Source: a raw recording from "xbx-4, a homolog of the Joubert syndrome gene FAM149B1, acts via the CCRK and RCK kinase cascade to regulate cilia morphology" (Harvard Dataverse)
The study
The authors examine XBX-4, the worm homolog of the Joubert syndrome protein FAM149B1, in sensory cilia. They film GFP-tagged XBX-4 in amphid, phasmid and AWA cilia of wild-type worms and of mutants lacking normal DYF-18, the worm CCRK kinase.

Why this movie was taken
It is one of many recordings collected to make kymographs and measure particle velocities. All recordings were deposited, including those filed as not moving or discarded, so movement should not be assumed. This is a live dyf-18(ok200) mutant head, imaged at the cilia of the AWA olfactory neuron. Grey is XBX-4::GFP from a gpa-4-derived AWA promoter (promoter and tag order inferred from the file name); dendrites and autofluorescence may also appear. One channel (488 nm), single plane, so anything out of focus is missed. 280 frames, 0.301 s apart, 0 to 83.9 s; 512 x 512 px, 0.133 µm per pixel. No stimulus is recorded; age, immobilisation and orientation are unknown. Lightly smoothed, fixed contrast, gamma 0.5, no bleach correction; the brightest spots may clip. The stack was probably motion-aligned, so shifting black edges and whole-image jumps or rotations can be artefacts.

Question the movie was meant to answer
Where is XBX-4::GFP in the AWA cilia of a dyf-18 mutant, and does any of the signal move along them during the recording?

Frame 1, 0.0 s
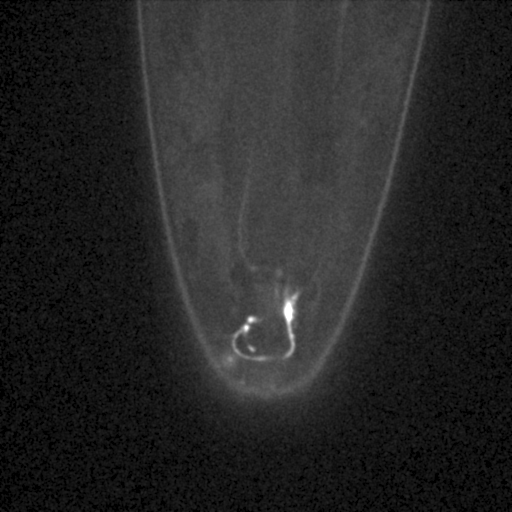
AWA is a pair of olfactory neurons, each sending a dendrite to the nose. In wild-type worms the dendrite ends in a highly branched cilium whose distal ends are embedded in the amphid sheath glia [PMC11593760], spreading membrane for odorant receptors. Intraflagellar transport (IFT) builds and maintains cilia: kinesin-2 motors carry trains toward the tip, and dynein-2 returns them. In other work, CCRK-family kinases such as DYF-18 act with the MAK-like kinase DYF-5 to restrain cilium length, partly through IFT and axonemal microtubules [PMC9391949]. The movie asks where XBX-4 sits without normal DYF-18, and whether it travels like IFT cargo.

At the start, XBX-4::GFP is concentrated in ciliary processes near the nose tip, while a thin fibre behind them, possibly a dendrite, is only faintly labelled. A very bright swelling, with short projections on its posterior side, joins a thin process that bends across the nose and curls back, about 18 µm in all, to two bright beads; a short side piece ends in another. This sparse, looping form suggests disturbed cilium architecture, although other branches may lie out of focus. The swelling could be a ciliary base or a site of accumulation, and the long arc might be one cilium or two overlapping. One frame cannot show whether XBX-4 is moving or parked.

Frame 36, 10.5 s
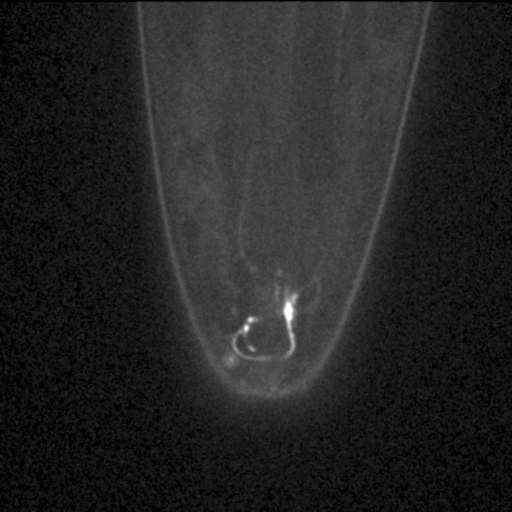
XBX-4 travels along this AWA cilium, in small packets that move away from the swelling toward the paired beads. The brighter patch on the stretch across the nose does not even out; it slides about 4 µm round the arc in ten seconds, at roughly 0.4 µm/s. A second patch moves ahead of it, one beyond that merges with the lower bead by about 4 s, and a further one comes onto the arc at about 5 s. On the limb beside the swelling, another packet covers about 2.5 µm between 4 and 10 s. Such steady, one-way travel fits IFT trains carrying XBX-4 outward from a base at the swelling. The speed is close to the roughly 0.5 µm/s reported for kinesin-II in worm cilia [PMC7018031], although this movie does not identify the motor.

Much of the XBX-4 nevertheless stays in place. The swelling, paired beads and side piece's end bead keep their positions relative to one another, so they are retained pools, or pools refilled as fast as they empty. The signal stays dim between the limb and the arc, where two cilia could meet or one could dip out of the plane.

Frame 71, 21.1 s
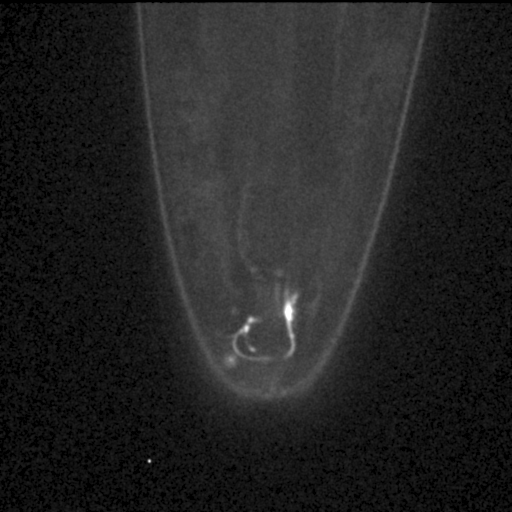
XBX-4 keeps leaving the swelling in discrete packets. A bright one departs at about 10 s and travels down the limb at about 0.42 µm/s, reaching the limb's far end around 20 s, just as the next departs. On the arc, another packet moves steadily toward the beads and is almost at the lower one by 21 s. All these clear packets move the same way, as expected of outward IFT from a base at the swelling; I see no comparably bright packet returning.

The small bright spot about 3 µm along the limb is a different thing. It stays put while the moving packet passes through it at about 13–14 s, so it is a fixed enrichment or a feature of the bend.

The larger pools keep their spacing. The side piece shows a faint, continuous connection back toward the paired beads, so it is probably a short branch, and the beads may mark a branch point where arriving XBX-4 collects. The beads dim gradually, which could be bleaching or defocus. The dim stretch across the nose persists, consistent with two ciliary processes meeting or one dipping out of the plane.

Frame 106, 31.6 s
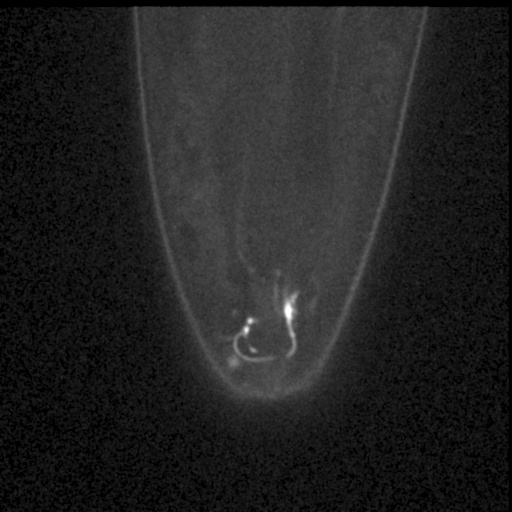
An XBX-4 packet that left the swelling at about 20 s runs the whole visible limb, covering more than 4 µm in ten seconds at about 0.42 µm/s and reaching the edge of the dim stretch by 31 s. Early in this interval the previous packet on the arc merges with the lower bead, and from about 25 s another moves along the arc in the same direction. Outward, IFT-like delivery therefore continues alongside the fixed pools. The spot about 3 µm along the limb stays in place as the packet passes it, which confirms that it is a local enrichment or bend rather than a train.

Swelling, paired beads and side branch keep their arrangement. The beads brighten briefly near 31 s as the head turns by about three degrees, so focus accounts for part of their earlier dimming; slow bleaching may account for some, because the tissue around them also fades gradually. The break across the nose looks sharper in the same moments. That again suggests a tilt through the focal plane rather than a cilium breaking, and leaves one looping cilium or two overlapping ones equally open.

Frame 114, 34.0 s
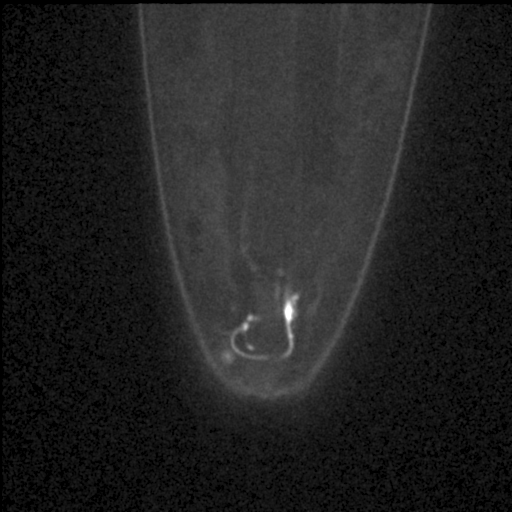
The worm's head turns by about five degrees, carrying the AWA cilia with it and shifting which stretches lie in focus. Over the same two seconds the paired beads dim by nearly half and the side branch's thin connection weakens. The break across the nose becomes only slightly less distinct: the stretch between the limb and the arc stays at roughly a third of the brightness on either side, so it is a dim bridge rather than a closed gap. Such coordinated changes point to focus, not to XBX-4 leaving the beads.

Transport continues beneath this. The XBX-4 packet that reached the end of the limb moves on into the dim stretch, where it becomes very faint, and packets on the arc advance a little under a micrometre toward the beads. If the packet in the dim stretch comes out on the arc, the two stretches belong to one cilium; if it stops, two ends meeting here would be more likely.

The swelling and beads keep their spacing, and the fixed spot on the limb stays about 3 µm from the swelling.

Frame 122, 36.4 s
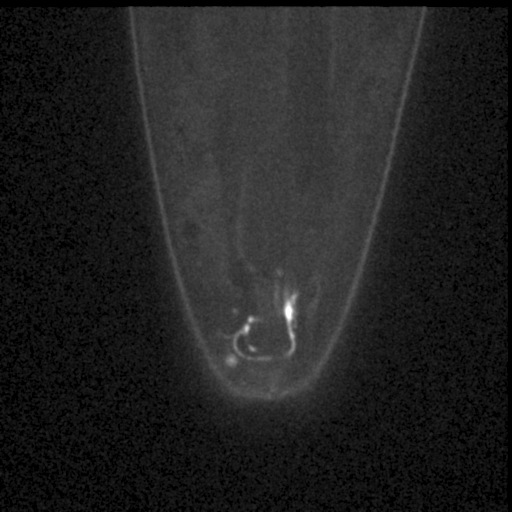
The head turns back by about three or four degrees, reversing the previous turn, and carries the AWA cilia with it almost as a rigid unit. The beads partly regain their brightness, as expected if they had tilted out of the plane rather than lost XBX-4. The pools keep their spacing and the fixed spot stays about 3 µm from the swelling. Meanwhile XBX-4 packets on the arc continue toward the beads, moving less than a micrometre in this short interval, and the packet in the dim stretch across the nose is too faint to follow with confidence.

Some other structures come into focus. A fine process meeting the outer bend of the arc sharpens, as do a round spot nearer the nose and a weaker one behind the bend. Their joint brightening suggests they came into the plane rather than gained XBX-4. The fine process could be a second, weakly labelled AWA branch, so this cilium may be less sparsely branched than I first suggested, though a crossing neighbour could look the same. The dim stretch persists, so one or two cilia remains unresolved.

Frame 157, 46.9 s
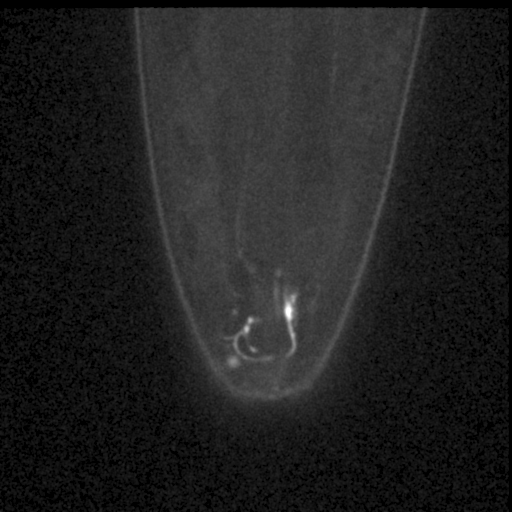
An XBX-4 packet comes onto the arc from the dim stretch at about 39 s. Its timing matches the packet that reached the end of the limb at about 31 s: crossing the intervening 3 µm would take eight seconds at a little under 0.4 µm/s, the speed seen on both sides. This is good evidence that limb and arc are one continuous cilium, with the base at the swelling and outward travel toward the beads. By 47 s the packet has gone a further 3 µm. Ahead of it another merges with the lower bead at about 46 s, and a weaker one starts down the limb at about 41 s. No comparably bright packet comes back.

The pools and the fixed spot 3 µm along the limb keep their places while the head makes small tilts. The fine outer process is clearer and joins the cilium about 1.5 µm before the lower bead, where the arc bends. With the side branch's thin connection also clear, several processes converge near the beads, supporting a branched region where XBX-4 collects. Because these processes fade and sharpen repeatedly, focus explains them better than growth. A faint dendrite-like fibre approaches from behind but is lost several µm short.

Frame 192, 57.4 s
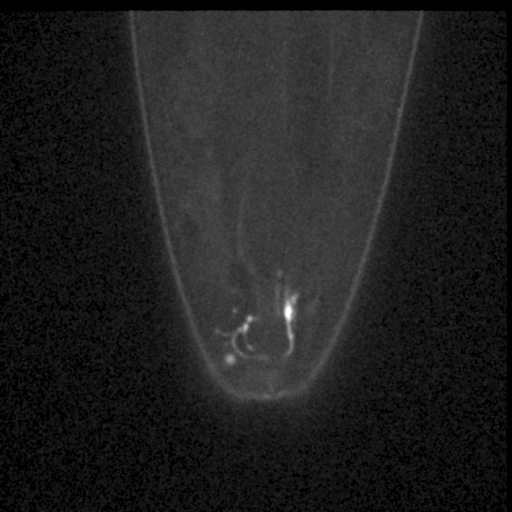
The long-running XBX-4 packet nears the end of the arc, covering about 4 µm in ten seconds to come within a micrometre of the lower bead. Behind it a fresh packet appears on the arc at about 51 s. On the limb, a weak packet reaches the far end at about 53–54 s and another sets out at about 52 s. Outward delivery is thus still running, in fainter packets than earlier, at about 0.35–0.4 µm/s. The swelling, the beads and the spot 3 µm along the limb stay fixed while the packets pass, so moving and retained XBX-4 coexist in this cilium.

The fine outer process now shows a small end spot and reaches roughly half a micrometre farther from the beads. Real extension is possible, but the process also changes angle and had lengthened and shortened in view before, so a tip rotating into focus is more likely. It supports a slender branch with a little XBX-4 at its end; I see no packet moving along it. Across the nose the arc's end fades, as expected from defocus. The dendrite-like fibre trends between beads and swelling without a visible connection.

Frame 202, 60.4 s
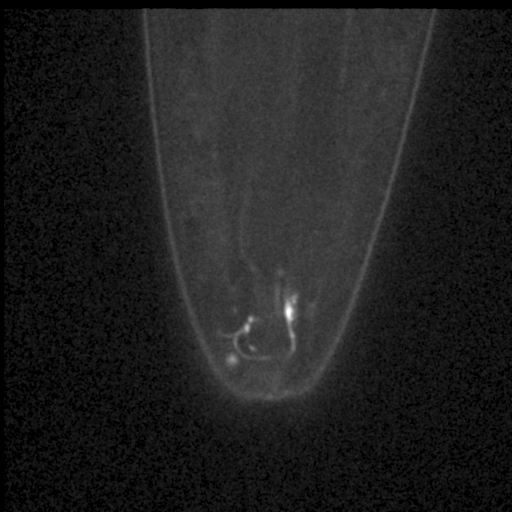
Another XBX-4 delivery reaches the paired beads: the packet that has been crossing the arc merges with the lower bead at about 59 s and can no longer be told apart from it. The next packet advances about a micrometre along the arc behind it, and a weak one continues down the limb, all at about 0.35–0.4 µm/s and in the same direction. The beads do not brighten on arrival, so one packet is small beside the resident pool, or XBX-4 leaves about as fast as it comes.

The head turns by a degree or two. The limb now seems to bend smoothly into the arc, but the stretch across the nose has not filled; the end of the limb has dimmed toward it, which makes the path look more even. The side branch's thin connection and the fine outer process's end spot fade over the same interval, so a tilt through the focal plane is the best explanation. The outer process's lost tip also argues that its recent lengthening was not growth.

The swelling, the beads and the spot 3 µm along the limb hold their places.

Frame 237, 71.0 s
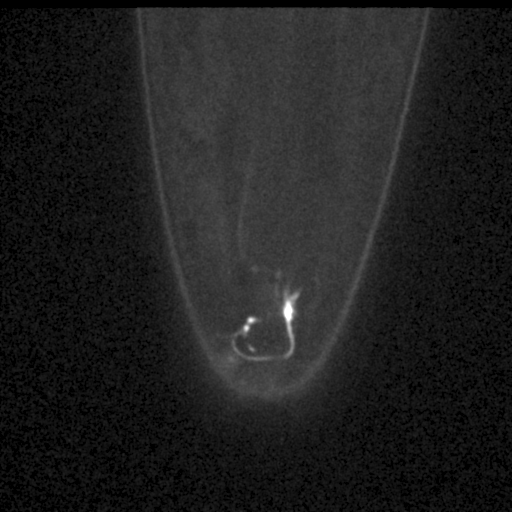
XBX-4 traffic and head movement both show in this interval. A packet on the arc reaches the lower bead at about 69 s. As the picture sharpens at about 70 s, a bright packet emerges from the swelling and starts down the limb; by 71 s it is about 2 µm out, and it obscures the fixed spot just ahead, which therefore need not have dispersed.

The head turns about five degrees at 62–63 s, dimming the beads, and then turns back. From about 69 s the AWA ciliary path moves into the plane. Swelling, beads and arc brighten together while the cuticle at the nose tip, the round spot nearer the nose and the fine outer process blur or fade, so a focus shift explains this better than a wave of XBX-4 entering the cilium. The path now looks unbroken from the swelling across the nose to the beads. The stretch that had looked like a gap is still only about a third as bright as its neighbours, as expected if one cilium dips there.

Behind it, the faint dendrite-like fibre bends toward the processes behind the swelling through a broken row of dim spots. It may therefore supply the swelling, which would suit a ciliary base there.

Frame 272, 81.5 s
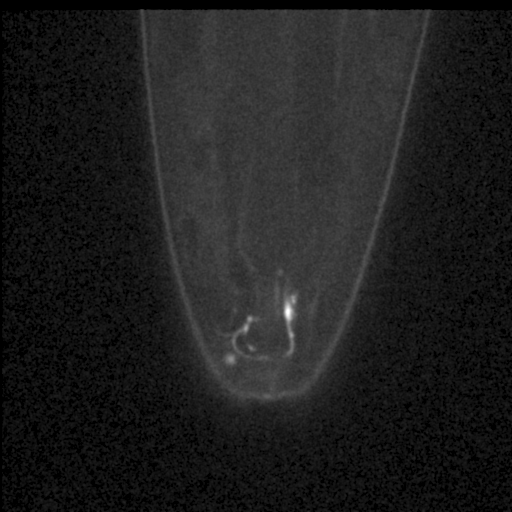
The XBX-4 packet that left the swelling near 70 s travels down the limb at about 0.33 µm/s, from about 2 µm out at the start of this interval to between 5 and 6 µm by its end. It passes through the spot 3 µm along the limb at about 75 s, and the spot is left in place behind it. The spot is therefore a fixed enrichment or bend that the passing packet had obscured, and outward transport continues late in the recording.

The dyf-18 mutant's head slips back through the focal plane, mostly at 77–78 s during a brief turn of several degrees. The beads and swelling dim and the roughly 2 µm break across the nose becomes obvious again, just as the nose cuticle, the round spot nearer the nose and the fine outer process sharpen. Bleaching or export of XBX-4 would not brighten those structures together, so the break is again best read as the cilium dipping out of the plane.

Before the shift, the dendrite-like fibre ran almost continuously through its row of spots to just behind the swelling, strengthening the case that it supplies a ciliary base there. The projections behind the swelling now resolve into separate strands, perhaps branches, with no visible traffic along them.

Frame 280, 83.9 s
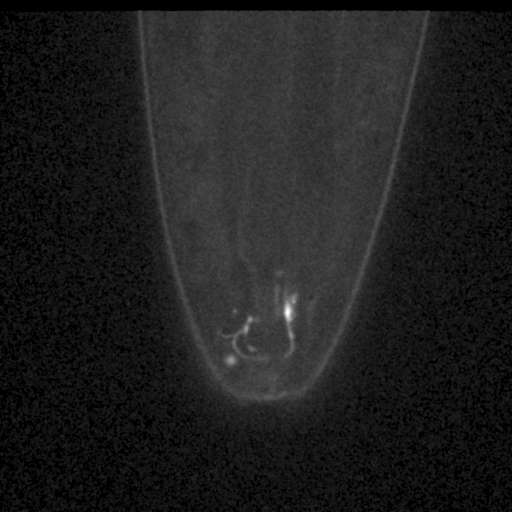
The last bright XBX-4 packet fades near the end of the limb, and no new bright one leaves the swelling in these 2.4 s. The pools stay where they were. The dyf-18 mutant's head settles a little further in the direction it had been slipping: the fine outer process sharpens into a line that joins the cilium just before the lower bead, and the small spot behind the bend becomes clearer, while the swelling, limb and arc soften. A focus shift explains this better than XBX-4 moving between branches. The process's return also supports reading its earlier fading as lost focus rather than retraction.

Over the whole movie, XBX-4 concentrates at a probable base and a probable branched region, and also travels between them in discrete packets, all the clear ones outward, at about 0.3–0.45 µm/s. One packet apparently crossed the dim stretch across the nose, so a single looping cilium is favoured. The steady pools could reflect retention or balanced exchange, since returning XBX-4 might be too dispersed to see. The motor carrying the packets is not identified, and this movie alone cannot show that losing DYF-18 causes the cilium's form or the speed.

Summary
AWA extends a dendrite to the nose, where its cilium holds odorant receptors; IFT motors supply that cilium, and in other work CCRK-family kinases restrain cilium length, partly through IFT [PMC9391949]. In this dyf-18 mutant, XBX-4::GFP labels a sparse, looping process. It is concentrated in a swelling (probably the ciliary base) and in paired beads about 18 µm away, probably a branched region. These pools, and a spot about 3 µm along the limb, stay in place from 0 to 83.9 s.

Between the pools XBX-4 moves. Discrete packets leave the swelling (clearest at about 10, 20 and 70 s), run down the limb, round the arc and merge with the lower bead (about 22, 46, 59 and 69 s), at about 0.3–0.45 µm/s. The packet that leaves at 20 s reaches the limb's end at 31 s, and one emerges on the arc at 39 s as expected if it crossed the dim stretch.

Head turns and focus changes cause most of the other visible changes. The roughly 2 µm stretch across the nose stays at a third or less of its neighbours' brightness throughout; it looks joined at 71.0 s only because the whole path brightens. The pools are dimmer by the end, probably from defocus with some bleaching.

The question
XBX-4 lies along the visible AWA ciliary processes and is strongest in the swelling and beads, with weaker signal in the side branch, the fine outer process and possibly the dendrite; 0.0, 46.9 and 71.0 s show this best. The matched packet at 31 and 39 s favours one looping cilium.

Yes, some of it moves. Travel is from swelling toward beads; no returning packet of similar brightness is evident on the limb, though weak return traffic is not excluded, especially on the arc. No movement is evident in the side branch, outer process or strands behind the swelling. The speed is close to that reported for kinesin-II in worm cilia, about 0.5 µm/s [PMC7018031], but the motor is not shown here. In one wild-type recording XBX-4 moved along the AWA stalk at about 0.8 µm/s, and in another dyf-18 recording at about 1 µm/s along a long process, so the slow speed here cannot be attributed to loss of DYF-18 without more animals.

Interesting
1. XBX-4 packets keep arriving at the paired beads, yet the beads do not grow brighter. Return could be too dispersed to see, or each packet may be small beside the pool. Confidence is high for outward travel, low on what happens next. FRAP of the beads, and two-colour imaging with an IFT protein, would test exchange and whether the packets are IFT trains.

2. The packets are slow. Kinesin-II acting without the faster OSM-3, partial impairment of this animal, or a tilted cilium foreshortened in the image could each explain it. Confidence is high for the projected speed, low for the cause. Filming tagged kinesin-II and OSM-3 in several wild-type and dyf-18 worms would separate these.

3. Several strands project backward from the swelling (clearer at 83.9 s). In other work, prolonged loss of IFT makes ectopic branches grow from the AWA periciliary membrane [PMC11593760]; these could be similar, although some transport persists here. Confidence is moderate that they are real, low on identity. Transition-zone and periciliary membrane markers would locate the true base.

